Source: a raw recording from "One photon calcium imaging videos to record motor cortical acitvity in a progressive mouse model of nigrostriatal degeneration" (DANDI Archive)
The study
MitoPark mice gradually lose nigrostriatal dopamine neurons. The authors recorded MitoPark and control mice repeatedly, at several ages, during a reach-to-grasp task, to follow motor cortical activity and skilled movement as striatal dopamine declines.

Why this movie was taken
It is one recording of many in that series, not chosen for what it shows. MitoPark mouse ncb1789, 20-week age point, freely moving; no reach times are given. Viral CaMKII-GCaMP6f (brighter when calcium rises as a neuron fires) labels excitatory neurons in primary motor cortex (M1), listed as layer 5 intratelencephalic, viewed from the side through a prism lens with a head-mounted one-photon microscope at 20 Hz. Left: fluorescence with out-of-focus glow; any blood vessels look dark. Right: same field, local dF/F with field-wide changes removed, zeroed at each pixel's 25th percentile; active neurons flash as bright spots, but vessel edges can also show with motion or width changes. Excerpt 0-59.45 s, 171 frames, each averaging 7 raw frames (about 0.35 s), so fast events are blurred. No motion or bleaching correction; fixed contrast set for this movie alone; scale not recorded; view may be rotated or mirrored.

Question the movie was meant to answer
Which M1 neurons are active during the session, when, and how does activity vary over time and across the field?

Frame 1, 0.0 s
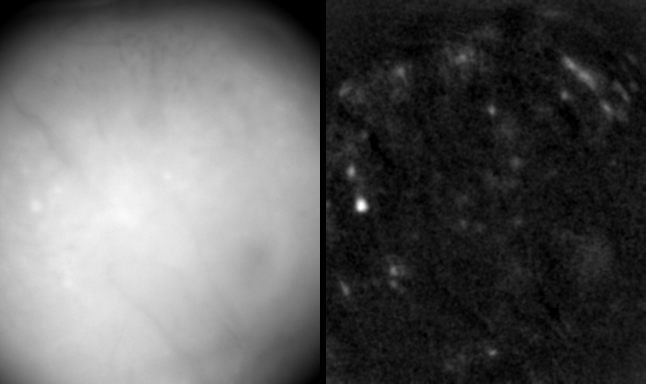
M1 excitatory neurons are firing sparsely as the excerpt opens: one cell is strongly active, and the rest of the population sits near its own baseline. Listed as layer 5 intratelencephalic cells, these neurons are known from other work to excite one another locally and to project to other cortex and the striatum on both sides (PMC10601372). There their glutamate input meets nigral dopamine, which tunes striatal output and, through basal ganglia-thalamic loops, feeds back on cortex. MitoPark mice lose that dopamine gradually, and by 20 weeks their dorsal striatal dopamine is clearly reduced (PMC11612846), so the recording asks which neurons still fire, when, and how strongly. Spikes open calcium channels, and GCaMP6f brightens within tens to hundreds of milliseconds and then decays more slowly, so a bright soma reports recent firing, probably a burst.

The strongest cell is a compact, soma-like spot that also stands out in raw fluorescence, with a dimmer neighbour just beyond it; several fainter spots are scattered across the field and may be weakly active or out-of-focus cells. Vessels cross the tissue as dark, branching lines. The elongated streaks near one edge of the field could be out-of-focus neurons, processes or vessel movement; a single frame cannot tell. Behaviour is unknown here, so this firing cannot be tied to a reach.

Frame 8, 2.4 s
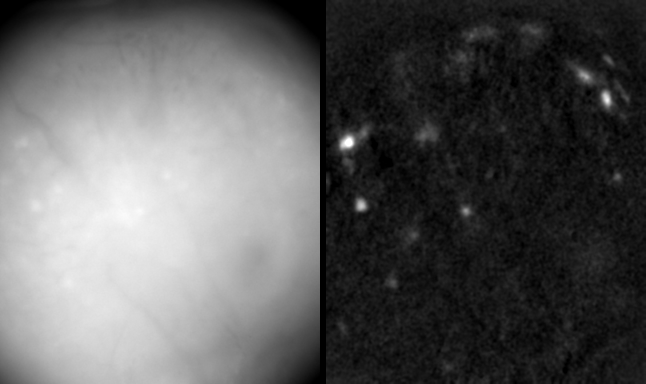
Activity passes between M1 neurons rather than rising across them together. The cell that led at the start dims over about 1.4 s, then rebrightens within one 0.35 s frame and starts to fade again by 2.4 s. The first fall has a time constant of roughly 2 s. That is slow for GCaMP6f after a single spike, but a strong burst in a heavily labelled cell could clear this slowly, so continued spiking is not required; the rebound, however, needs a second burst. A neighbour along the same side builds up in steps over roughly 2 s to become the brightest cell, now visible in raw fluorescence too, as if successive bursts outpaced calcium clearance. Other cells flash within the first second and fall to half or less by 1.4-1.8 s. A lower side cell, later to show no more than a residue at 2.4 s, brightens briefly at 1.4-1.8 s, and one near mid-field is only now switching on.

These staggered onsets suggest separate inputs to each cell, though shared drive with different thresholds is possible. The main edge streak swells smoothly to a peak near 1 s and then declines while the tissue hardly moves, and a compact spot beside it brightens independently by 2.4 s. Both behave like calcium signals, so out-of-focus neurons or processes are the likelier source.

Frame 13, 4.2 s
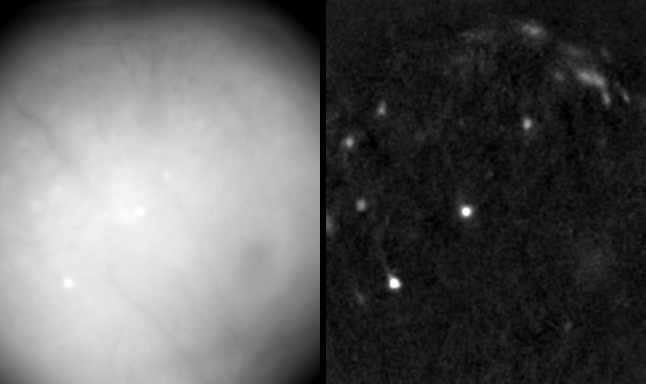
Firing has moved to a new pair of M1 neurons, and one now shows part of its dendritic tree. The two earlier leaders fade over about 1.5 s. The mid-field cell climbs until about 3.5 s and then holds in raw fluorescence, so it was probably adding spikes faster than calcium could clear and then just fast enough to balance clearance. The lower side cell, which had fired only a weak burst at 1.4-1.8 s, jumps within two frames of 2.8 s to become one of the brightest, standing out in raw fluorescence too, which suggests a stronger burst.

A thin process lights up with that soma, weakens at 3.8 s and looks stronger again at 4.2 s. It is probably the apical dendrite, filled by calcium entry as spikes travel back from the soma. Calcium signals in layer 5 cells are known to rise and decay faster in dendrites than in somata (PMC6974354), so its return may mark another burst that the loaded soma hides, although the change is close to the noise.

Two other cells join, one from 3.1 s and one only at 4.2 s. By the field edge, the compact spot fades while the neighbouring streak broadens, so the source of that signal remains mixed or uncertain.

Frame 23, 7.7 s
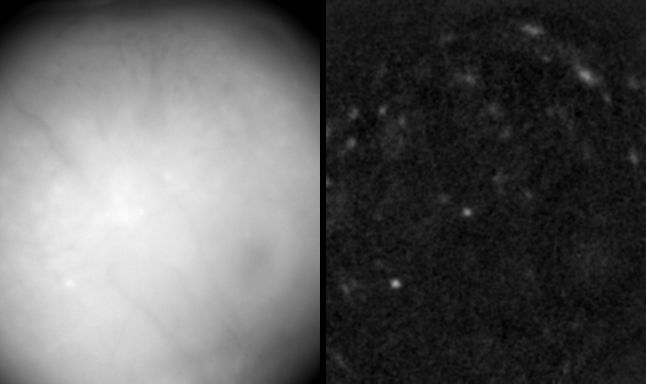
Two M1 neurons sustain their firing until about 5.9 s and then stop, while weaker activity passes to other cells. The cell with the dendrite stays saturated to 5.9 s, but its dendrite does not simply darken: it is nearly dark at 4.9 s and lights again by 5.6 s, just before the soma reaches its highest raw fluorescence at 5.9 s. That is probably another burst, with back-propagating spikes showing first in the fast-clearing dendrite. The mid-field cell also holds its raw level to 5.9 s. Both then fall together, with time constants of about 2 s, and remain visible at 7.7 s. A smooth fall like that can be calcium clearing after a large load, so their spiking may have ended rather abruptly.

Beside the field border, one side cell peaks at 4.9-5.2 s and fades. Its neighbour peaks at 4.5 s and refires at 6.3 s, as a third beside them lights by 6.6 s. A fourth flashes at 7.0 s and is faint by 7.7 s, probably a short burst. Their closeness and overlap would fit shared local input, but their different onsets argue against one synchronous volley.

Striping around the vessels at 5.2 s marks a brief tissue movement of under a pixel, while these somata hold their places, so their signals are probably calcium.

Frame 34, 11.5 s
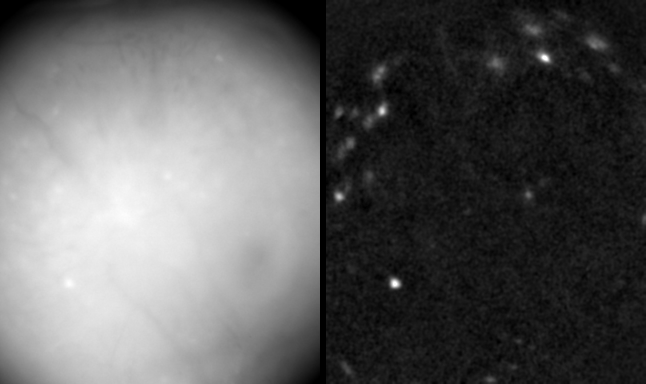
The M1 neuron with the visible dendrite fires again, about as strongly as before, while a group of cells along one side becomes active. That neuron has fallen to about a quarter of its raw peak by 8.4 s, then saturates by 9.1 s as its dendrite lights. The dendrite darkens at 9.8-10.1 s and returns at 10.8 s. Raw fluorescence follows the same course under the saturated soma, sagging to 10.1 s and rising again to a second peak at 10.8 s. This supports repeated bursts whose back-propagating spikes show clearly in the fast-clearing dendrite and only as a ripple in the soma.

The mid-field cell fades out, so these two cells, which declined together earlier, now differ.

The side group takes turns: one cell peaks near 9.1 s, another near 10.1 s, and two strengthen by 11.5 s. Shared input or local excitation could raise activity here, but the staggered peaks still argue against one volley.

Beside the edge streaks, a compact spot lights by 8.4 s and by 11.5 s also stands out in raw fluorescence, so it is probably a neuron. The blurred band near it at 9.8-10.1 s could be out-of-focus processes or movement.

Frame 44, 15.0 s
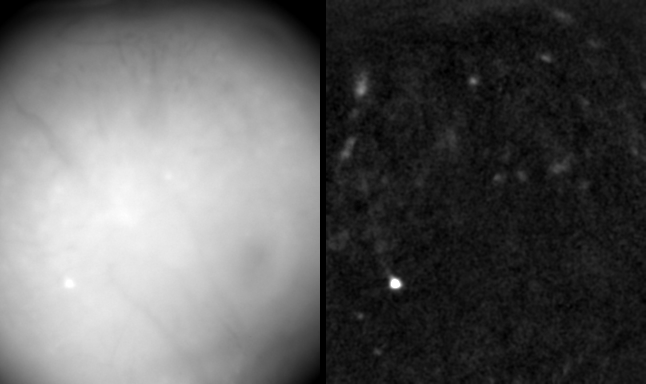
Firing concentrates in the M1 neuron with the visible dendrite while the side group and the cell beside the edge streaks quiet down. The dendrite-bearing soma dips at 12.2 s and recovers by 12.6 s as its dendrite lights; the dendrite fades by 13.3 s and lights again from 14.3 to 15.0 s. Each time raw soma fluorescence rises a little too, though not above its earlier peaks, so renewed bursting, rather than slow clearance, probably keeps calcium high. This cell has now been active for about 6 s; sustained excitatory input could do this, but the movie cannot identify its source.

The side group's latest leaders fade by 12.6 s, then two others brighten together at 13.3 s and dim together by 14.3 s; one of them is the neighbour that led at 2.4 s. That pair may share input, so staggered firing is not the rule throughout this group. Another member strengthens by 15.0 s. A lone neuron on the side away from the streaks and patches also bursts at 13.3-13.6 s.

The compact spot beside the edge streaks declines over about 3 s at the same rate as after its 8.8 s peak, so this may be clearance alone. Dim mid-field patches appear from 14.0 s, possibly weakly active or out-of-focus cells.

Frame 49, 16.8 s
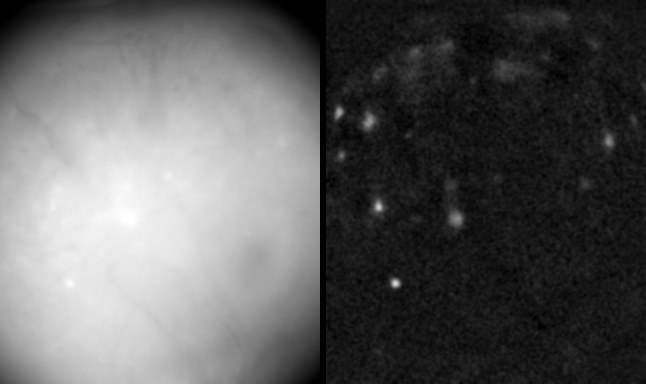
Firing spreads from one dominant M1 neuron to several across the field. The dendrite-bearing soma holds its level until about 16.1 s, by which time its dendrite is dark, and then falls at the rate it fell before, so its spiking has probably stopped and residual calcium is clearing.

Meanwhile, two cells switch on at 15.7 s, one on the same side and one near mid-field. A side-group cell follows at 16.1 s, and a cell on the opposite side starts at 16.1 s and is distinct by 16.4 s. All four remain active at 16.8 s, some now visible in raw fluorescence. Recruitment within about a second across distant cells could reflect a shared input, but cells elsewhere in the excerpt start at nearly this rate already, so chance overlap is at least as likely. Briefer activity persists: one side cell peaks at 16.4 s as another lights at 16.8 s.

A faint band joins the mid-field soma to a second patch from 16.4 s, possibly a dendrite or an out-of-focus neighbour. Broad glow near the vessels could be deeper neurons, neuropil or tissue movement.

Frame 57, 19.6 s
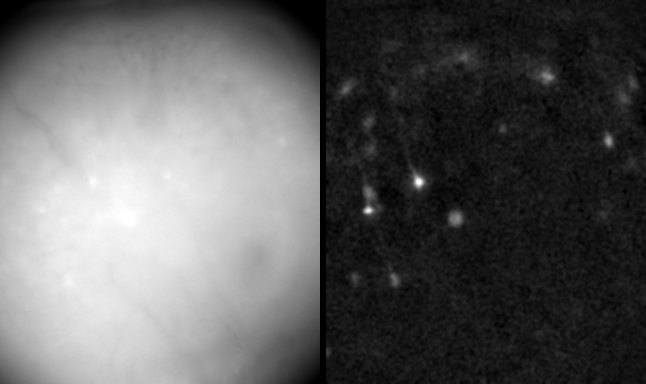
The four M1 neurons recruited together by 16.8 s now go separate ways. The same-side cell fades by 19.2 s and the mid-field cell dips at 17.1 s, then recovers and stays active. The opposite-side cell peaks at 18.2 s, while the side-group cell weakens, partly rebounds at 18.5 s and dims again. Any shared input probably influenced their onset more than their duration.

A previously quiet neuron appears faintly at 17.8 s, ramps unevenly, and by 19.6 s stands out in raw fluorescence. Its thin process lengthens visibly as the soma brightens, probably because repeated back-propagating spikes fill the apical dendrite with calcium; the dendrite is not growing. The opposite-side cell lights a similar process at 18.2-18.5 s that fades before its soma, again fitting fast dendritic clearance.

These processes run toward the same field edge, supporting their identity as apical dendrites and suggesting that the pia lies that way. Some blurred patches there could therefore be dendritic tufts. Another side cell, with a short process, flashes only at 19.6 s.

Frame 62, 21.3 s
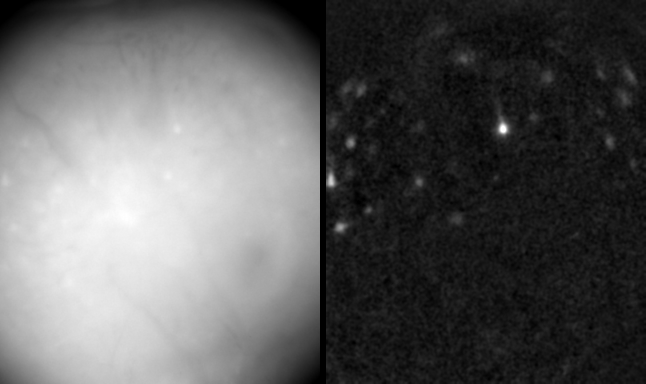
Strong firing passes from one M1 neuron to another, with little overlap between their peaks. The neuron that led at 19.6 s loses most of its long dendritic signal within one frame, while its soma dims gradually, with a time constant of about 2 s, and is still faintly visible at 21.3 s. Spiking probably dropped sharply, leaving somatic calcium to clear slowly.

The side cell with the short process is still brightening at 19.9 s, then fades over about 1.4 s. That fade is no slower than clearance elsewhere, so a burst of well under a second could produce it. The rounded mid-field cell also weakens.

A central neuron that had fired a weak burst at 18.5 s rises from 20.6 s and saturates by 21.3 s, standing out in raw fluorescence as its process lights. That process runs toward the same field edge, strengthening the apical-dendrite reading. This speed suggests a burst or rapid spike train.

On the side, a cell cut off by the field edge appears at 20.3 s, dips at 21.0 s, then strengthens at 21.3 s as two neighbours switch on. These offsets fit staggered recruitment, but do not show that one cell drives the next.

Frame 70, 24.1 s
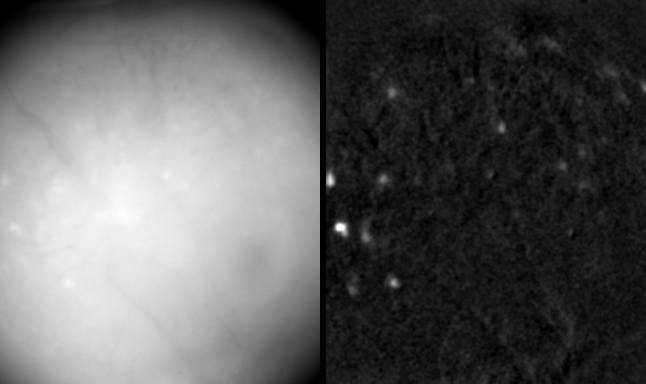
Strong firing shifts from the central M1 neuron to a cluster along one side. The central neuron's apical dendrite stays lit at 21.7 s and has largely darkened by 22.4 s; it lights again at 22.8 s as the soma rebrightens, a small second burst. The soma then falls with a time constant near 1.4 s, which needs no further spikes.

In the cluster, one cell dips at 21.7 s, saturates by 22.4 s and remains so, which suggests sustained bursting. A second lobe appears against it at 23.4 s, peaks at 23.8 s and weakens by 24.1 s, probably an overlapping neighbour firing briefly. A lower cell brightens from 22.4 s, peaks near 23.1 s with a short process, then fades as the cell beside it peaks at 23.4-23.8 s. That second cell is the dendrite-bearing neuron of the earlier bouts: it occupies the same place and its long dendrite lights again at 23.4 s. So nearby cells take turns, and an earlier leader has returned.

Vessel outlines and fine texture emerge at 24.1 s as the tissue shifts, perhaps because the mouse moved. The shift is only a fraction of a pixel, so the edge-cut cell's doubling is more likely firing than displacement, and two newly lit cells nearby are probably firing too.

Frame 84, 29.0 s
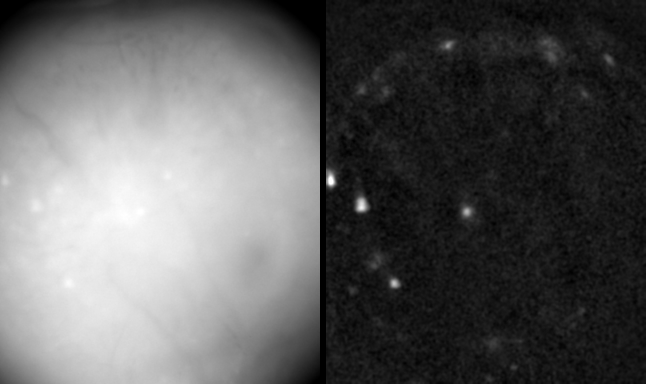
Three M1 neurons that led earlier in the excerpt fire again, as the side cluster's recent leader goes quiet. That leader falls from 24.1 s with a time constant of about 1.4 s, ordinary clearance, and refires weakly at 26.9 s; the lobe against it flashes alone at 25.9-26.2 s. The side cell that led at 0 s, weakly active from 25.5-25.9 s, saturates by 27.6 s as a process lights toward the presumed pial edge. By 29.0 s that process has dimmed while the soma stays bright, again fitting a strong burst and faster dendritic clearance.

The dendrite-bearing neuron is nearly silent by 25.9 s, then fires strongly at 28.3 s with its dendrite lit and dims at 29.0 s. The mid-field neuron that held from 3 to 6 s is active at 25.9-26.2 s, faint by 28.3 s and bright again at 29.0 s: two separate bouts. Cells that return after many seconds of quiet probably receive recurring excitatory input or are more excitable than their neighbours.

The edge-cut cell stays bright in place even when movement-like texture subsides, so it is probably firing persistently. Patches near the presumed pial edge keep changing and could be dendritic tufts, out-of-focus cells or movement.

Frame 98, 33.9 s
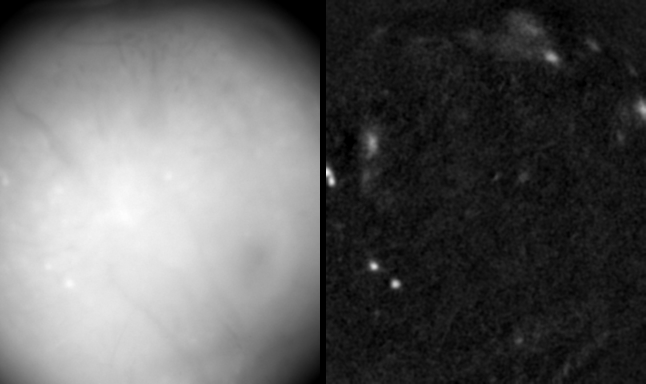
Firing narrows to two persistently active M1 neurons, then a third joins. The side cell that fired from 27.6 s fades through 29.7 s and is faint by 30.8 s, while the mid-field cell's bout also ends. The dendrite-bearing neuron dims by 30.4 s, saturates at 30.8 s, dips at 31.5 s and saturates again at 32.2 s, its dendrite lighting with each rise. Repeated bursts on recurring excitatory input, rather than slow calcium clearance, would explain this pattern. Its neighbour turns on at 33.2 s and peaks at 33.9 s, visible in raw fluorescence, while the dendrite-bearing cell dims: again the cells overlap but peak apart.

The edge-cut cell looks saturated until it narrows into two lobes at 33.2-33.9 s, but in raw fluorescence it peaks at 31.5 s and declines smoothly from then on with a time constant of about 2 s, so its firing probably stopped well before the saturated signal shows it. A cell cut by the opposite border climbs gradually from 31.5 s. Briefer activity includes a side cell flashing at 30.8 s and again at 32.2 s.

Striping at 30.8 s marks a small tissue movement. The elongated patch that strengthens by 33.9 s lies along a vessel, so vessel movement or width change is at least as likely as firing.

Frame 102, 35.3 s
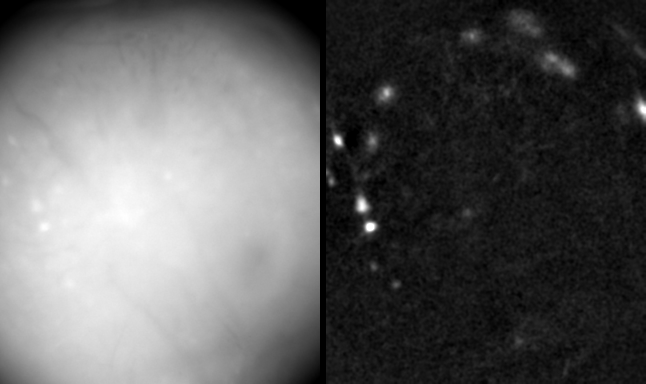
M1 firing moves within the side population, and several cells start almost together. One cell is faint at 33.9 s and strong by 34.6 s, when an adjacent pair and a more distant cell also appear. The lower cell of the pair, not seen firing strongly until now, saturates by 35.0 s. Its partner, the cell that led at 0 s and fired again near 28 s, strengthens through 35.3 s, and both stand out in raw fluorescence. The distant cell climbs more gently, so a shared input may set the onset while each cell's own drive sets its firing rate, though chance overlap is possible. The cell at the opposite field border does not share this onset: it has been climbing steadily since before 33.9 s and simply reaches saturation by 35.3 s, so it gives no support to a field-wide recruitment.

The two lower cells fade, the first to dim being the dendrite-bearing neuron. A cell above the new pair flares at 34.3 s and is weak by 35.3 s, probably a short burst. The edge-cut cell keeps fading smoothly while neighbouring somata hold position, which favours calcium clearing after its firing ended over displacement. The patch along the vessel changes little, and its source remains uncertain.

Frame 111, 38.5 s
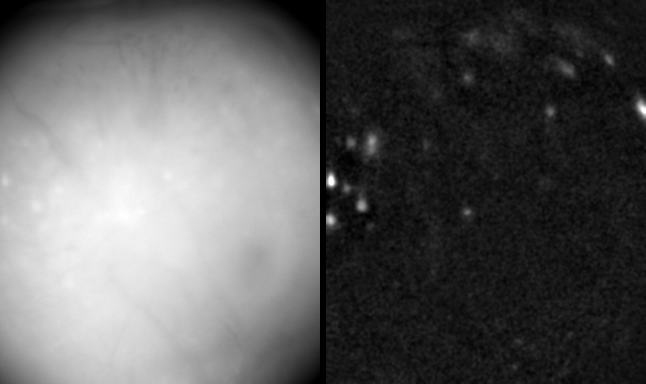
The recently recruited M1 pair loses its shared timing while other neurons start new bouts. Both cells dim by 36.4 s, but the upper one rebounds at 37.1-37.4 s before fading again, whereas the lower simply decays, with a time constant near 1.6 s. Calcium clearance alone cannot produce that rebound, so the upper cell probably fired a second burst; shared input may have started the pair without sustaining it.

The mid-field neuron switches on again from 35.3-35.7 s, peaks near 36.4 s and declines over about 2 s. Faster up than down is what one burst followed by clearance would give, so tapering spikes are not required. A cell nearer the presumed pia follows, strongest at 37.1-37.4 s. At the opposite border, one cell stays saturated throughout, the longest firing in the field just now.

The edge-cut cell brightens again by 36.4 s while the pair holds position, which supports renewed firing over displacement. A second cell at that border jumps from near baseline to bright between 37.4 and 38.1 s, with only a small shift and no measurable change in focus, so it is probably a burst. A blurred neighbour strengthens by 38.5 s. Patches toward the presumed pia fade, their source still uncertain.

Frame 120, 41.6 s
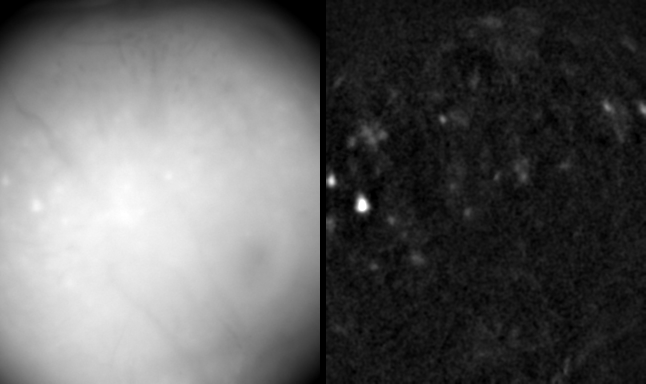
Strong firing concentrates in one M1 neuron of the side cluster, while many others show only brief or weak activity. That neuron brightens at 39.2 s, dims by 39.9 s, then saturates by 40.6 s and stays so through 41.6 s, still climbing in raw fluorescence. Calcium clearing from the first rise could not produce the second, so it probably fired a short burst and then sustained spikes on renewed excitatory input.

Both cells at the nearby field border dim by 39.9 s; the upper partly recovers by 41.6 s, but the lower stays faint. The dominant soma holds position, which argues against sideways displacement, so their firing probably eased. At the opposite border, the long-active cell also fades as a neighbour appears at 39.9 s.

A lower side cell lights at 39.9 s and fades by 41.3 s, probably after a short burst. In mid-field, a neuron lights at 40.9 s with a long process toward the presumed pia. The process shortens by 41.3 s and is gone by 41.6 s while the soma is still faintly lit, again fitting an apical dendrite that clears first. The blurred side patch spreads into several lobes at 41.6 s while the field barely shifts, so overlapping out-of-focus neurons are more likely than tissue movement.

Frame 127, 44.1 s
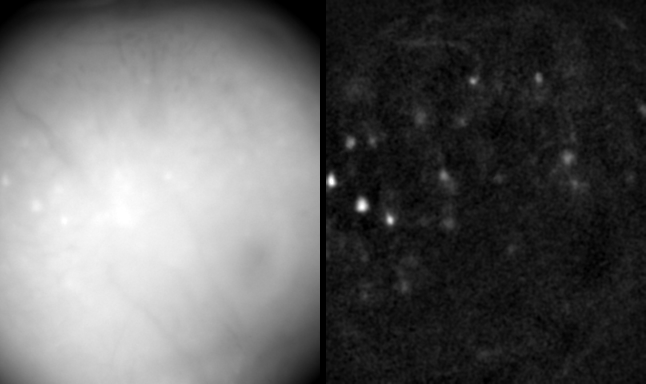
Three neighbouring M1 neurons in the side cluster strengthen within about 0.7 s, an unusual departure from the turn-taking seen there so far. The dominant cell and the edge-cut cell both weaken after 42.0 s. The edge-cut cell recovers first, by 43.0 s, when a lower neighbour that was weak at 42.7 s also rises; the dominant cell follows at 43.4 s, with the neighbour now strongly active and visible in raw fluorescence. A shared excitatory input or mutual excitation could produce this, as could chance; the tissue hardly moves, so displacement could not. By 44.1 s the neighbour and the dominant cell ease while the edge-cut cell stays bright, so timing is shared more than duration.

Elsewhere, a cell toward the presumed pia switches on at 42.0 s and holds nearly steady, probably through continued spiking. A curved line running from beside it toward the pia at 43.7 s may be its dendrite or a vessel edge. On the opposite side, a soma brightens at 43.4-44.1 s below another faint process running the same way. The blurred side patch condenses and fades as a distinct soma-like spot appears beside it at 43.7 s, supporting overlapping neurons there. A mid-field cell lights only at 44.1 s.

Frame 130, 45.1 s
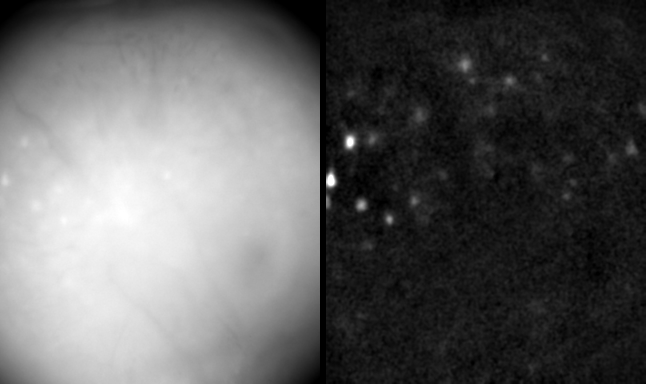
The three M1 neurons that strengthened together in the side cluster now separate, and strong firing moves to an upper neighbour. The dominant cell and the lower one fade smoothly from 43.4 s, each losing nearly half its signal by 45.1 s. The dominant cell falls at the rate it showed after earlier bouts, so calcium clearance after a shared start could explain it without tapering spikes. The edge-cut cell stays bright and jumps in raw fluorescence at 45.1 s, which suggests it receives additional input or keeps bursting. The upper neighbour, which also led at 2.4 s, holds weak through 44.4 s, rises sharply by 44.8 s and saturates at 45.1 s, now visible in raw fluorescence: turn-taking has resumed. A second border cell also reappears at 44.8 s. The fading somata hold position, so displacement is an unlikely cause.

Elsewhere, the mid-field cell that lit at 44.1 s dims by 44.8 s, probably after a short burst. Toward the presumed pia, two active cells fade while a broader spot appears beside one of them at 44.8 s and strengthens. Both are visible together at first, so this is a separate source, perhaps a slightly out-of-focus neuron.

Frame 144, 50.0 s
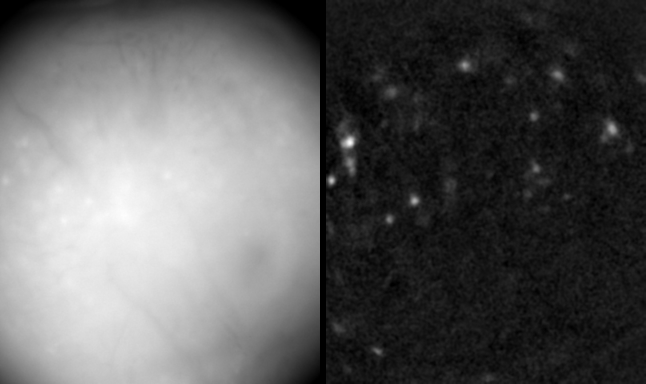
The edge-cut M1 neuron reaches its strongest firing, and two others peak with it as the rest of the side cluster fades. Its saturated signal hides the rise, but raw fluorescence climbs from 45.1 s to a maximum near 46.5 s, well above its earlier peaks, and then eases. The lower cell, which had been fading alongside the dominant one, strengthens from 45.8 s and saturates by 46.2 s while the dominant cell nearly disappears by 47.6 s. Any drive they shared has not kept them together.

The cell toward the pia, probably the broad spot noted earlier, sharpens into a saturated soma by 46.5-47.6 s, so it is a neuron; one beside it peaks earlier, at 45.8 s. The lower cell and this one then decline with time constants near 3 s, about twice the usual here, so their spiking probably did taper.

The upper neighbour nearly vanishes by 47.6 s and rebrightens in place by 48.6 s, so it has probably fired another burst. The elongated glow beside it could be out-of-focus neighbours or vessel movement.

New activity appears across the field: one mid-field cell is brightest at 49.3 s, and two distant cells strengthen by 50.0 s. A neuron on the side away from the presumed pia bursts from 48.3 s, peaking at 48.6 s; firing has been scarce there.

